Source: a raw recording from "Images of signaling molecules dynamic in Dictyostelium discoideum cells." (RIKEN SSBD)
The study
The authors filmed starved Dictyostelium amoebae by confocal microscopy (Olympus FV1000, 60x/1.35 oil) to compare two chemotaxis signals at the cell membrane: soluble guanylyl cyclase (sGC), which makes cGMP, and the lipid PIP3. Cells in the collection migrate spontaneously or receive the chemoattractant cAMP as a micropipette gradient, a uniform step or brief pulses.

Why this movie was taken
It is the unstimulated case: wild-type AX2 cells, starved 5-7 h, migrating on glass in buffer with no applied cAMP. Three panels show one field. Left, green: PHPKB-GFP, a PIP3 reporter. Middle, magenta: sGCN-Halo-TMR, the N-terminal localisation region of sGC, not the full-length enzyme. Right: merge. Single confocal plane, 0.11 µm per pixel, 51 frames 5 s apart, 0 to 250 s. Lightly smoothed, fixed contrast per channel (gamma 0.85), with no bleach or drift correction in preparing this copy. Events above or below the plane, or faster than 5 s, can be missed. A black strip at the bottom edge is taller in the last frame than in the first; its cause is not recorded, so the field may have been shifted.

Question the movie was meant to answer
Without applied cAMP, where and when does each reporter appear at the cell membrane, and how do the two compare?

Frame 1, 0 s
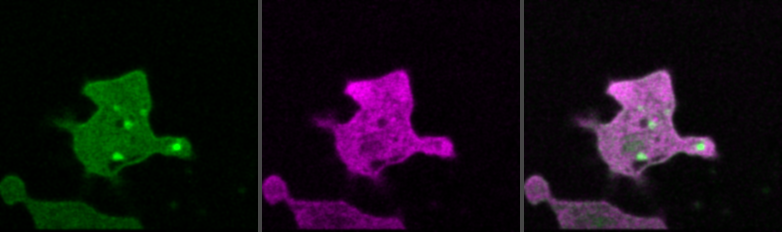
These starved Dictyostelium amoebae are at the stage when they can sense cAMP, but none is applied here, so any polarity has to come from the cells themselves. PI3-kinase makes PIP3 at the membrane, typically where actin drives a protrusion, and PTEN removes it; PHPKB-GFP binds that lipid. sGC makes cGMP, which promotes myosin II filament assembly. In other work, its N-terminal region associates with the actin-rich cortex at the leading edge. sGCN-Halo-TMR therefore reports where the enzyme could be recruited, not cGMP production. The movie tests whether the two signals arise together or separately.

The central cell has no single front yet: it extends a broad, two-cornered lobe, a narrow arm on the opposite flank and a thin process. sGCN is enriched in the lobe, most strongly at one corner. PHPKB is not similarly raised there, so a thicker cell region alone is unlikely to explain it. PHPKB is mostly cytosolic, with a faint outline and no distinct membrane patch, implying little local PIP3 in this plane. Its bright internal spots, one in the arm, are probably endocytic compartments or reporter aggregates. sGCN is depleted from a rounded area, probably the nucleus, where PHPKB remains. Which protrusion will win is still open.

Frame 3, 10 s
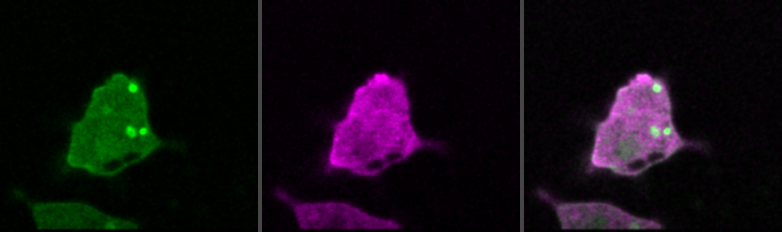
The cell is dropping its side arm and becoming more compact: the arm narrows by 5 s and leaves only a faint thread by 10 s, and the notch beside the lobe fills in. Myosin II contraction of the cortex probably drives the arm's withdrawal, though loss of adhesion could contribute. At 10 s the specks lying on the glass also blur, so the imaging plane has moved slightly away from the surface; part of the arm's disappearance, and the loss of the opposite thin process, may only be low-lying membrane going out of focus.

sGCN redistributes within the same seconds. It concentrates in small bumps on the lobe's end, which could be ruffles or small blebs, and at a basal corner that pushes out slightly by 5 s. It also marks the tip of the shrinking arm at 5 s, so here it is not purely a marker of advancing edges; it may follow dense cortex in either state.

PHPKB forms a thin rim along the basal corner at 5 s, about 1.7 times its cytosolic level, and is weaker there by 10 s, a first sign of brief local PIP3 overlapping sGCN. Its fading could be partly the change of plane. The lobe's sGCN-rich bumps show no comparable PHPKB rise, so the two signals can also separate.

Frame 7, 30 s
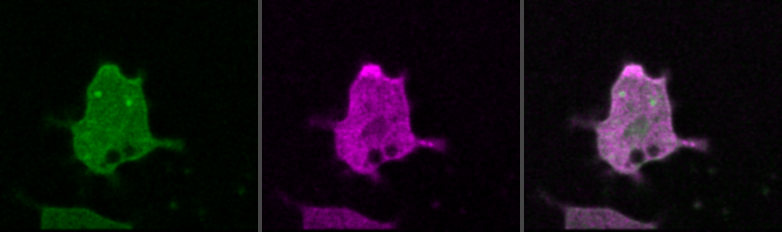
The cell is beginning to favour one end: sGCN gathers into a single cap at the lobe's tip while fading from the basal corner. The cap is not fixed. It spreads along one shoulder at 15 s, shifts across the end by 25 s, and at 30 s fills a narrow knob that has pushed outward, while a small spike beside it carries less sGCN. This fits sGCN following newly assembled, actin-rich cortex, although actin is not imaged.

PHPKB is not absent here but is much the weaker signal. A thin rim runs along the sGCN-rich shoulder at 15 s, is hardly raised at the cap by 20 s, and stays near 1.5 times cytosol at 25 and 30 s, when sGCN is about twice its own. sGCN enrichment thus persists while any PIP3 is slight and changeable.

The specks on the glass are sharp again from 15 s, and thin processes are visible on both flanks: the opposite process had only left the plane, while the broad arm really has shrunk to a thread. That thread carries sGCN-rich beads by 30 s. Two vacuoles excluding both reporters become rounder at the base; they could be contractile vacuoles or macropinosomes. The bright PHPKB spots move and dim, probably partly by leaving the plane.

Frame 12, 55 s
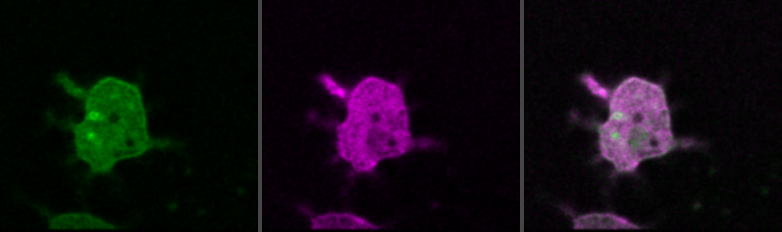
The cell abandons the end it seemed to favour: the sGCN cap is largely gone by 35 s and its knob merges into a smooth, rounded outline. My earlier reading of an emerging front was premature; this was a short-lived protrusion. Rapid loss suggests that sGCN's binding sites, probably in cortical actin, turn over within seconds.

A new protrusion then appears on a side flank. A small sGCN-rich bump there at 40 s blurs by 45 s, an apparently isolated tip appears at 50 s, and a rod almost reaching the body is visible at 55 s. It probably grew partly off the glass and swung into the plane, so its growth rate cannot be read. sGCN fills it well above cytosolic level; PHPKB is present but much weaker, with no strong PIP3 patch.

Both basal vacuoles vanish by 35 s, compatible with contractile-vacuole discharge or movement out of focus. PHPKB-bright internal structures, one ring-like at 55 s, may be endosomes carrying PIP3.

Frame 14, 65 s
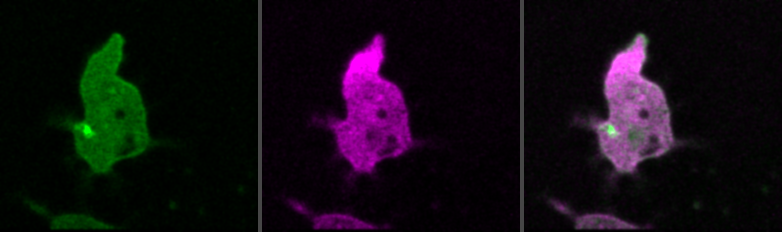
The cell now commits to a substantial pseudopod. The side rod gives way by 60 s to a broad lobe on the same flank, which lengthens by roughly 3 µm over the next 5 s while the base stays put. So the end I called abandoned has a growing front beside it, though whether the rod itself widened or merged is unclear.

sGCN fills the lobe rather than only lining its membrane, while PHPKB there stays near body level, so thickness alone cannot explain the enrichment. The lobe also lacks visible vesicles, suggesting a dense actin network that sGCN binds and organelles cannot enter.

sGCN is weaker at the extreme tip, most clearly at 60 s, perhaps because new cortex lags behind expanding membrane, as in a bleb. A thin PHPKB rim there could be slight PIP3, or a mismatch between channels if they were scanned sequentially.

PHPKB's strongest signal instead gathers at the base of the side process by 65 s, probably clustered endosomes, although local membrane PIP3 is possible.

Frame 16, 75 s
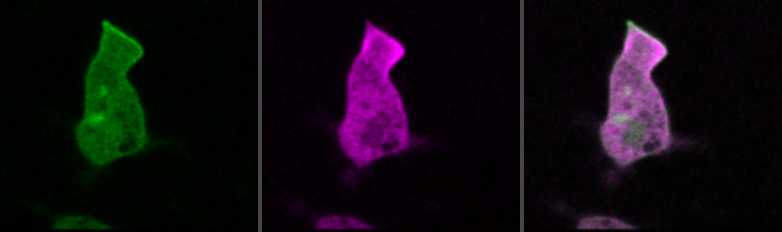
The cell keeps its front but rebuilds it, widening the pseudopod into a broad edge while the rear follows slightly. At 70 s a rounded bulge swells from the lobe's side beside a thin tip; by 75 s a nearly straight edge spans both. Between 65 and 70 s the specks on the glass vanish and background falls in both channels, so the imaging plane has moved up into the cell; changes across that one step are partly a different slice of the same pseudopod.

sGCN is gone from the lobe's base at 70 s and concentrates in the bulge, then in the lateral corner and margins. The dense network that filled the lobe may have disassembled as assembly moved to the new edge, or it may lie lower, near the glass.

PHPKB now marks the membrane: a rim on the bulge at 70 s becomes a brighter line along the whole front at 75 s, about twice its cytosolic level and stronger than on the flanks. That rise happens in an unchanged plane, so real local PIP3 is more likely than the channel mismatch I raised earlier. Here PIP3 accompanies the widening; whether it was already present higher up when sGCN filled the lobe cannot be told. The two overlap along the front, but PHPKB peaks along the edge and pointed tip, sGCN at the lateral corner.

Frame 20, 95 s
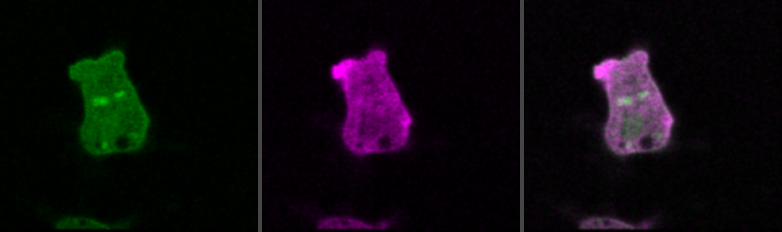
The cell gives up the pseudopod it had widened and starts a new one beside it. PHPKB's line along the front is mostly gone by 80 s, as is sGCN's corner enrichment, and the straight edge rounds into a blunt lobe. The PIP3 patch was therefore brief and did not secure this front, so calling the cell committed at 65 s was too strong.

sGCN partly refills the lobe by 90 s, yet the lobe then collapses to a small knob by 95 s. At 90 s an sGCN-rich bump appears at its base, and within 5 s becomes a strongly enriched protrusion. PHPKB shows no matching rise there, another case of sGCN recruitment without detectable PIP3. sGCN also marks the opposite flank, which sharpens into a corner.

The cell shortens by roughly a quarter as the rear also draws in, probably through myosin II contraction. Basal vacuoles give way to one rounder, larger vacuole by 90 s, consistent with contractile-vacuole fusion and filling. PHPKB-bright bodies move and separate, as endosomes would.

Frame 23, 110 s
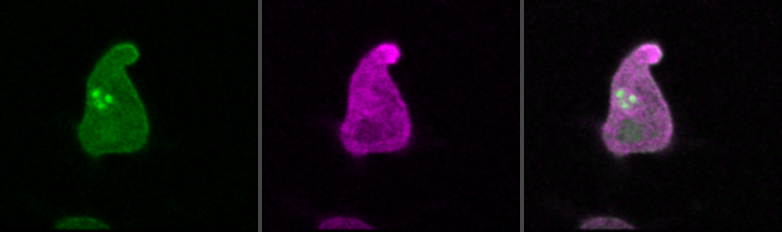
The cell reverses its choice between two competing protrusions. The sGCN-rich side bump loses its enrichment by 100 s and its corner is smoothed away by 105 s, while the neighbouring knob narrows to a small sGCN-rich tip and swells by 110 s into a hooked pseudopod about 2 µm wide. My 95 s reading that the old lobe was being abandoned for the bump was therefore wrong: strong sGCN recruitment did not predict which protrusion survived. The two may compete for actin regulators or membrane tension, but neither is measured here.

sGCN fills the hook's end, whereas PHPKB forms only a modest rim around it, suggesting a little PIP3 alongside much stronger sGCN recruitment. sGCN also returns briefly to the rear flank's corner at 105 s and is gone by 110 s.

The rear vacuole disappears between 105 and 110 s while the adjacent, probable nucleus stays visible, favouring contractile-vacuole discharge over a focus shift. PHPKB-bright bodies regroup, probably endosomes moving through the plane.

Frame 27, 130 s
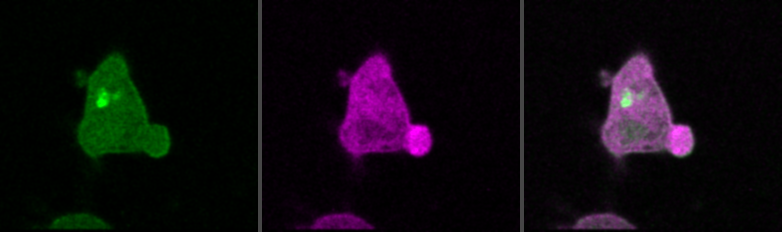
The cell gives up the hooked pseudopod and starts a new protrusion at the corner of what had been its rear, so its polarity is not yet fixed. sGCN already leaves most of the hook by 115 s, lingering at its inner tip through 125 s while the hook shortens; by 130 s only a blunt cone remains. The hook's survival at 110 s was therefore only temporary.

Between 125 and 130 s a rounded lobe about 3 µm across appears, strongly filled with sGCN. PHPKB stays near body level inside it, with only a faint outer rim, so recruitment again outpaces any detectable PIP3. Its speed and roundness suggest a pressure-driven bleb, but the sGCN filling suggests cortical material is already present; it could also have entered the plane from above or below. The small bud on the opposite flank lacks this enrichment.

PHPKB briefly outlines a ring inside the cell at 115 s, supporting membrane-bound endosomes over solid aggregates.

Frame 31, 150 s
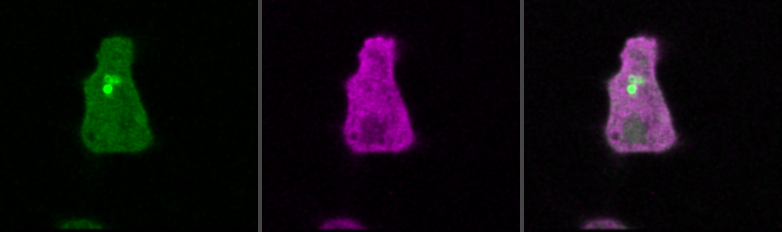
The cell runs two protrusions at opposite corners, drops both, and returns to its old apex. By 135 s the basal lobe has lengthened and become angular, with sGCN shifted to its outer edge; this favours an actin-rich pseudopod over the simple bleb I suggested. The bud on the opposite flank, which lacked sGCN at 130 s, becomes an arm with an sGCN-rich tip. A distinct PHPKB rim, about 1.8 times cytosol, outlines that arm's end at 135 s but is mostly gone by 140 s, while sGCN stays. This narrow arm therefore carries real but very brief PIP3, and the basal lobe, equally rich in sGCN, carries almost none.

sGCN fades from the basal lobe before the lobe shrinks to a point by 145 s, while the arm shortens with its tip still marked. Both are absorbed by 150 s, probably with myosin II contraction.

Meanwhile a haze beyond the apex at 145 s becomes a sharp, blunt pseudopod about 3.5 µm wide. It probably extended out of plane before appearing here; background also falls slightly in both channels at 150 s, so the plane may have risen to meet it, and its growth rate cannot be read. sGCN marks its end and margins only moderately; PHPKB shows no clear patch there.

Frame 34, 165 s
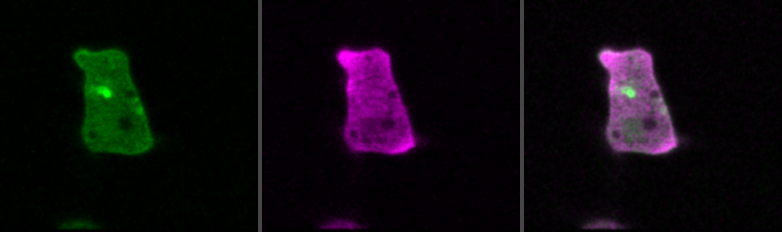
The cell drops its apex pseudopod and starts another on that pseudopod's side. By 155 s sGCN has left the blunt end, which rounds into a smooth dome, so the return to the old apex at 150 s was only brief. At 160 s sGCN gathers in a narrow patch on a slight shoulder of the flank, with no matching PHPKB rise. By 165 s a knob about 2 µm wide stands there, filled with sGCN, while the old tip shortens and flattens. Recruitment was thus visible before most of the outgrowth, probably on newly assembling actin cortex.

PHPKB adds a distinct rim on the knob at 165 s, reaching about 1.8 times cytosol, so PIP3 becomes detectable one frame after sGCN. sGCN also lights up the opposite basal corner at 165 s, about twice its cytosolic level, where PHPKB shows no comparable patch. Two distant sites are again active together, and only one of them carries clear PIP3.

Beside the probable nucleus a vacuole reappears at 155 s and enlarges by 160 s, consistent with contractile-vacuole refilling.

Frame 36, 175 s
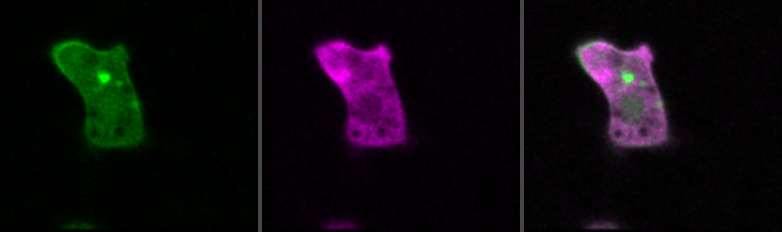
The cell turns the corner it was building into a broad pseudopod, but not by steady growth. By 170 s the knob has sunk into a nearly straight apex and most of its sGCN is gone. The distant basal corner loses its sGCN in the same 5 s, so the paired activity at 165 s was brief. A haze beyond the apical corner suggests membrane extending out of plane; by 175 s a lobe about 5 µm wide reaches roughly 3 µm farther out there.

The cell's contents move with it: the probable nucleus shifts about 2 µm toward the apex between 170 and 175 s, after staying almost in place for the previous half minute, while the base narrows and advances by only about 0.5 µm. Myosin II contraction of the rear may squeeze cytoplasm forward into the new lobe, although myosin is not imaged.

PHPKB now forms a continuous rim around the lobe's outer edge, about twice its cytosolic level and brighter than on the flanks, so this is one of the clearer PIP3 patches so far. sGCN fills the lobe unevenly, with a strong patch at its trailing base and more near the end. As at 75 s, the two share a protrusion but peak in different places. A small bud on the opposite apical corner is sGCN-rich, without comparable PHPKB.

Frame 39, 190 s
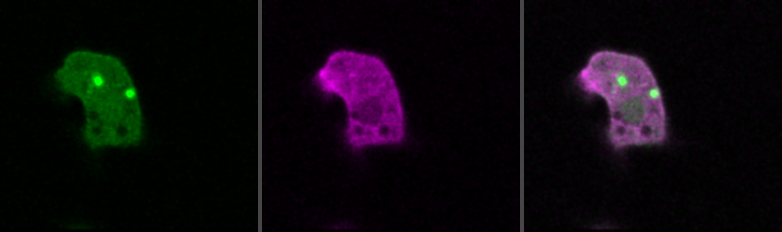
[190 s] The cell abandons its apical pseudopod and moves protrusive activity down that pseudopod's inner flank, so the lobe formed at 175 s was another short-lived front. By 180 s the PHPKB rim has largely faded, the sGCN patch at the lobe's base has gone, and sGCN sits in a sharp cap at the tip. The rival apical bud loses its sGCN and rounds off. The marked tip then draws back by more than 1 µm by 185 s, so an sGCN cap again does not predict continued advance.

sGCN next lines the inner flank, and by 190 s a blunt, sGCN-rich outgrowth projects there with haze beyond it, probably membrane out of plane. PHPKB shows no matching patch, so this new site also recruits sGCN without detectable PIP3. The apex smooths into a dome while the base stays put, so little net migration results.

PHPKB's new bright spot on the opposite flank is compact and lacks matching sGCN; an endosome entering the plane seems likelier than a membrane PIP3 patch.

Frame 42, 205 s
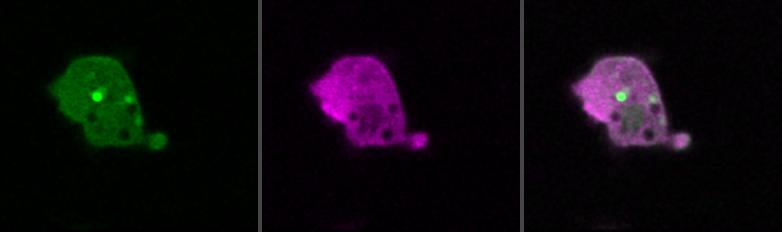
[205 s] The cell spreads protrusive activity along its whole inner flank, filling in the concave side rather than extending one tip. sGCN's patch at the 190 s outgrowth fades by 195 s, when a thin thread reaches outward. By 200 s a broad lobe fills much of the hollow, with two strong sGCN patches along it; by 205 s these spread into a weaker, wider zone, strongest at the basal edge. sGCN probably binds a newly built actin network that then partly disassembles or disperses. PHPKB shows no matching patch, so this broad front also forms without clear PIP3.

At the opposite basal corner, a faint process at 200 s becomes a rounded knob about 2 µm across, joined by a faint neck. It carries both reporters, with a PHPKB rim suggesting some PIP3; it may be a bleb or a process tip entering the plane.

PHPKB's flank spot moves inward by 195 s, then largely gives way to fainter spots, supporting an endosome.

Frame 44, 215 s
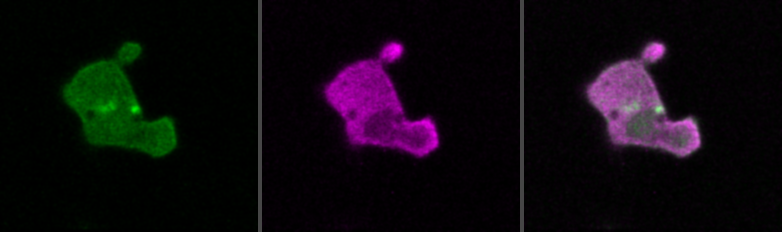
The cell turns away from the inner flank and builds its basal knob into a broad pseudopod, so the 205 s flank front was another short-lived one. The flank's sGCN largely fades as its edge smooths and then draws inward. The knob nearly doubles to about 3.5 µm across by 210 s, and by 215 s it is a lobe over 4 µm broad whose thin neck has become a wide connection to the body. That favours a growing pseudopod over an isolated bleb, though part of it may have entered from out of plane.

PHPKB outlines the knob strongly at 210 s, about 1.8 times cytosol and relatively brighter than sGCN there, a clear PIP3 patch. By 215 s it has weakened, when sGCN marks the outer edge and the lobe's centre is near cytosolic level. Here PIP3 peaks first and fades while sGCN persists, perhaps on remaining actin cortex, so sGCN does not always come first as it did at 160-165 s.

At the apex, a thin process becomes an sGCN-rich knob with only a faint PHPKB rim, so a second site competes. One PHPKB body appears as a ring at 210 s, again supporting endosomes. The basal vacuole near the neck is gone by 215 s, through discharge or displacement.

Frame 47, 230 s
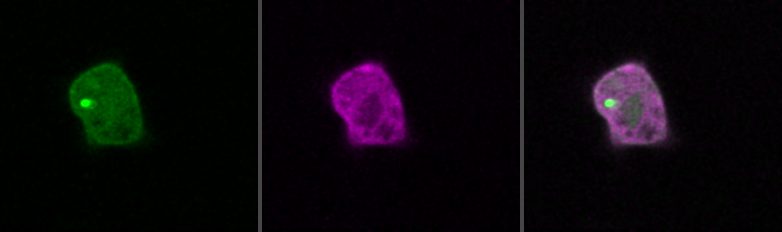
The cell withdraws both competing pseudopods and becomes compact, so neither became a lasting front. By 220 s sGCN has left the basal lobe's outer edge and dimmed in the apical knob, though both remain nearly full size. The basal lobe then pulls in by about 1 µm by 225 s and another 2.5 µm by 230 s, while the knob shrinks to a bead and disappears. Loss of sGCN binding thus precedes retraction, perhaps because supporting actin disassembles before myosin II contraction and membrane tension draw the lobe back. The cell's cross-section falls by about 30% between 215 and 230 s, more than a shape change within one plane would give, so the cell probably also rounds up in height.

sGCN next lines the opposite apical flank at 225 s, about twice its cytosolic level, then fades there as a patch appears at the apex by 230 s. The flank stays smooth and does not advance, so sGCN can mark cortex without protrusion; the apical patch could be the absorbed knob's cortex or a new site. PHPKB forms no matching patch at either. Its two bright bodies at 220 s lie inside the cell, and one nearly disappears by 225 s, consistent with endosomes leaving the plane.

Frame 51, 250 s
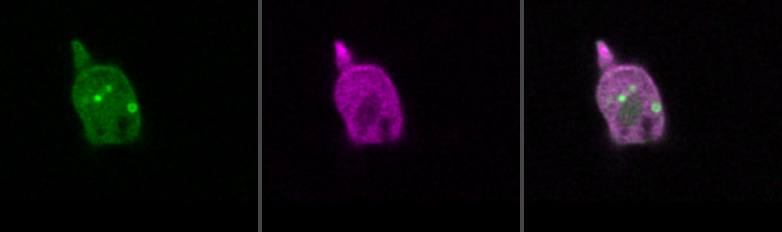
The cell ends by building one more narrow protrusion from an apical shoulder, while its base stays almost still. The apical sGCN patch from 230 s vanishes by 235 s without outgrowth. A new patch then marks the shoulder at 240 s, with faint haze beyond it, and by 245 s a rounded knob about 2 µm wide and roughly 3 µm long stands there. Recruitment thus again precedes the visible outgrowth, though part of the knob may have entered from out of plane.

sGCN fills the knob, then concentrates toward its distal half as it tapers into a pointed process by 250 s, probably because the actin-rich cortex there is remodelling. PHPKB outlines the knob at 245 s at nearly twice its cytosolic level, about as strong as on the broad lobes at 175 and 210 s, and has lost the rim by 250 s while sGCN remains. Clear PIP3 is therefore not confined to wide fronts, and again lasts about one frame. One PHPKB body by the flank now appears as a ring, again fitting an endosome.

Across the movie, sGCN marks most protrusions, while clear PIP3 patches are rarer and briefer. Neither guarantees a lasting front.

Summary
A starved Dictyostelium cell moves by pushing out actin-driven pseudopods and withdrawing others through myosin II contraction. Neither protein is imaged here; the movie shows the reporters and cell shape. Without applied cAMP, this cell kept making and dropping fronts. After withdrawing its first side arm (0-15 s), it extended an apical pseudopod that lengthened about 3 µm by 65 s, filled with sGCN. This widened at 75 s with a PHPKB line along its edge, then was lost by 95 s. Later protrusions formed at a hooked apex (110 s), a basal corner and flank arm (130-140 s), the apex again (150-175 s), the inner flank (190-205 s) and the basal corner (205-215 s). The cell rounded up by 230 s and ended with one narrow, sGCN-rich process (245-250 s). No front lasted more than about 40 s; starved cells elsewhere extend each pseudopod for about 12 s on average (PMC7725310). The nucleus and base still crept about 3-4 µm toward the apex, including one 2 µm nuclear jump at 170-175 s. The field itself did not detectably shift: specks on the glass stay in place at least to about 130 s, and the cell does not jump when the strip appears. The imaging plane did move, briefly at 10 s, upward for good between 65 and 70 s, and probably slightly at 150 s.

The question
The movie answers partly. sGCN appears repeatedly without applied cAMP: somewhere on the edge it exceeds 1.7 times cytosol in 35 of 51 frames, in most new protrusions and sometimes on smooth flank (225 s). It often fills the protrusion rather than lining the membrane (65, 130, 250 s). PHPKB makes comparable membrane rims only near 5-15, 70-75, 135, 165, 175, 210 and 245 s, on broad lobes and narrow knobs alike, each for one or two frames. sGCN is often raised without detectable PIP3 (95, 160, 190, 200 s), and the two can share a protrusion but peak at different places. The order varies: sGCN comes a frame earlier at 160-165 and 240-245 s, while PHPKB peaks first at 210 s. So they are separable here. One cell, one moving plane and 5 s sampling leave order, frequency and true absence of PIP3 uncertain, and sGCN does not report cGMP.

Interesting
First, sGCN sometimes leaves a pseudopod before it retracts (135-145, 215-230 s). Loss of supporting actin may permit collapse: sGC's N-terminal region associates with cortical F-actin (PMC11988041), and in the companion low-dose latrunculin movie full-length sGC closely follows an F-actin reporter. Full-length sGC might also promote contraction through cGMP. Confidence is moderate for the order, low for the cause. Image sGCN with LifeAct and myosin II-GFP at 1 s or faster, then repeat in sGC-null cells.

Second, PHPKB rims flash for 5-10 s while sGCN at the same site can persist or already be present. PIP3 may be an intermittent, self-triggered event laid over an actin cycle that does not need it; spontaneous PIP3 patches arise from excitable Ras in other work (PMC6432713). Weak PIP3, or PIP3 above or below the plane, could instead be missed. Confidence is low to moderate. Image both reporters in fast stacks, with and without the PI3-kinase inhibitor LY294002.

Third, compact PHPKB bodies sometimes resolve into rings inside the cell (55, 115, 210, 250 s) and carry no matching sGCN. They are probably endosomes or macropinosomes. New macropinosomes can retain PIP3, and PI(3,4)P2 rises on them after closure (PMC7616836), so which lipid PHPKB binds there is uncertain. Test with fluorescent dextran uptake, a PI(3,4)P2-specific probe and a PHPKB mutant that cannot bind lipid.

